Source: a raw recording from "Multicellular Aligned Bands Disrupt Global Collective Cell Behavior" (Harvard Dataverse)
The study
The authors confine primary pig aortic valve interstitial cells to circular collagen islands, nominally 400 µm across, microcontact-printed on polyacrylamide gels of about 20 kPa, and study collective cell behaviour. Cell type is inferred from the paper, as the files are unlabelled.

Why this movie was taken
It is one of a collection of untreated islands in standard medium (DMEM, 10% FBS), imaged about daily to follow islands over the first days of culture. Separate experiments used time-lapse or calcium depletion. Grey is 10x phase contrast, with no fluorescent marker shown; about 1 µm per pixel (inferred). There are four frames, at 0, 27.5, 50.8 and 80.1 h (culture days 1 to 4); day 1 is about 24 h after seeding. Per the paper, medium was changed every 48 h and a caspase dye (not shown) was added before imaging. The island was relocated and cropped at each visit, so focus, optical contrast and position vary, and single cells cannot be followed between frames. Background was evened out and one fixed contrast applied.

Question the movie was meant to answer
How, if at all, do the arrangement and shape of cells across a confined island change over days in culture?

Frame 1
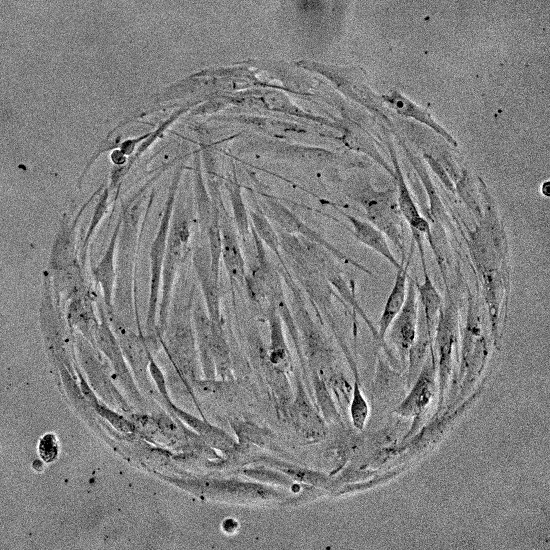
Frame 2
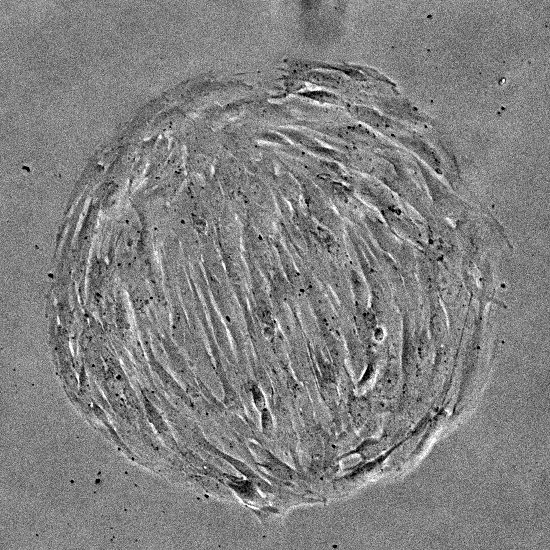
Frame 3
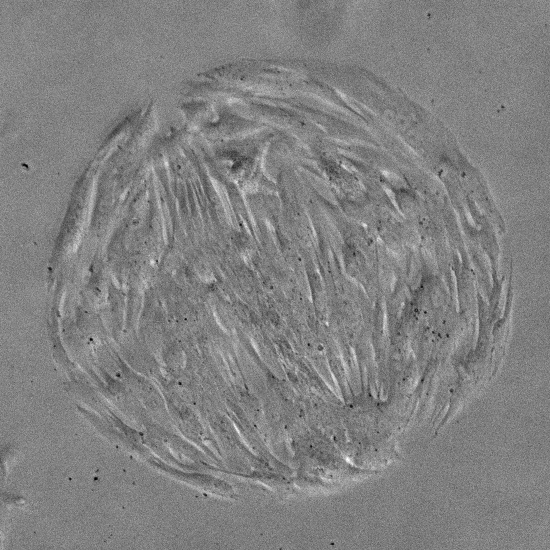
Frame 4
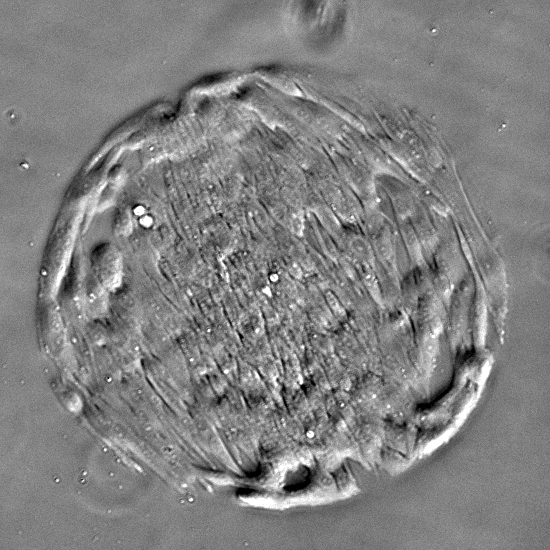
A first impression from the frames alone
A retracted stretch of rim later returns close to its earlier boundary. Frames: at 27 h cells reach a nearly smooth edge here. At the third frame the edge is recessed by tens of µm and spindle ends point outward. At 80 h a rim segment again occupies most of the earlier boundary, leaving only a narrow wedge. The notes stress that this opening persists, but much of the recess appears to have been refilled, so both axis ends recovered at least partly. Inference: enough adhesive collagen probably survived for cells to reoccupy it, which argues against wholesale ligand loss there. The rim may retract and rebuild in cycles rather than fail progressively.

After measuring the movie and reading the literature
Gap in cell island's rim refills next day
In a disc of heart-valve cells, a bite about 25 µm deep opened in the rim by the third day and was covered again a day later, while the notch seen then was a different stretch about 45 µm further along the rim.

What could not be tested comes first. There is one image a day, no collagen or adhesion marker, and the source paper could not be opened. How the rim came back, and whether it cycles, is therefore unknown.

What is seen: aortic valve interstitial cells are contractile and line up along one axis of these discs. At the lower right pole of this island the rim lies about 234 and 230 px from the centre on days 1 and 2, 205 px on day 3, and 238.5 px on day 4. The last value includes a halo; the corrected figure is about 226-230. The frames were aligned on gel specks, correcting a 2.1 degree rotation, and leaving out any speck changes nothing important. The bite was about 46 µm long and 25 µm deep, and its texture was close to bare gel while neighbouring rim was easily detected in the same image. So 1 of 1 targeted recess opened and was covered again. A stricter automatic rule scores it only 60% refilled, so 'close to' the old edge is right and 'fully' would not be.

One detail is wrong. The day-4 wedge, at about 57-63 degrees, is not the remainder of the bite at 42-54 degrees; it opened where the day-3 rim was complete.

Covered gaps also occur in 2 of the 3 other islands opened, robustly to alignment for the main examples; the third has no fourth day. In an automatic census 13 of 23 day-3 gaps were at least 80% refilled, though some detections are low-contrast. I tested whether gaps move to a neighbouring stretch. Only 5 of 13 refilled gaps had a day-4 gap within 18 degrees, no more than chance would give, so I do not claim it.

Inferred: cells probably re-spread on surviving collagen or on matrix they laid down, since the edge returns near the original outline. A contracted band that slid along the rim and spans the recess remains a real rival: the gap's edges shifted the same way, and smooth pockets lie behind the thick day-4 rim. Ligand loss there is made less likely, not excluded. Each frame is a single processed crop, not a projection or average; crop shift and rotation were corrected, and background flattening cannot easily create a local 25 µm dip absent from control sectors (inference).

The nearest paper I opened, PMC11285874, already shows repeated protrusion, retraction and detachment at patterned edges on the same gel type. What is left is a day-scale example in a valve-cell layer: real, but modest.

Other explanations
1. A rim band slid or was pulled along the circumference and bridges the recess without re-adhering (about 22%). For: both gap edges are displaced the same way; smooth pockets lie behind the day-4 rim. Against: textured cells span the old recess inside the rim. It would remove the surviving-collagen inference.
2. A flat layer invisible at low contrast covered the recess on day 3 (about 9%). For: low-contrast frame; rms 1.25 slightly exceeds bare gel; faint spindle tips enter. Against: neighbouring rim reads about 3.6 in the same frame.
3. Misregistration, crop or day-4 halo (about 4%). Against: leave-one-out fits all agree; halo bias 8-9 px against a rise of 33 px; the control sector shows no dip.
4. Adhesion to cell-secreted matrix rather than the print: not distinguishable from the leading account here.

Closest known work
Nearest, passages read: PMC11285874. Cell aggregates on adhesive micropatterns on polyacrylamide: within about 15 µm of the boundary, cells protrude and retract repeatedly, detach and are replaced. Same: patterned edge, same gel type, transient margin cover. Different: aggregates imaged continuously. Left as new: a gap about 25 µm deep in a valve-cell layer, present at one daily visit and covered at the next.
PMC8478414 (passages read): confined rat fibroblast layers are under prestretch and retract on soft substrates. Different: whole-layer retraction; no refilling in the passages read.
PMC13469578 (passages read): simulated epithelial holes that close or persist; interior holes, no adhesive boundary.
PMC12527913 (not opened, abstract only): epithelial gap closure by crawling or purse string.

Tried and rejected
Gap relocation as a general rule: neighbours were hand-picked, and the census found no excess of adjacent gaps. The 80 h wedge as the remnant of the recess: rejected. The dark top blob as a fiducial: it did not move with the gel specks. Global texture masks leaked into background. Speck registration of daily_island_20-1 failed; an assumed rotation was used and swept. Missing and not runnable here: time-lapse between visits, labelled collagen, in-focus day-3 image.

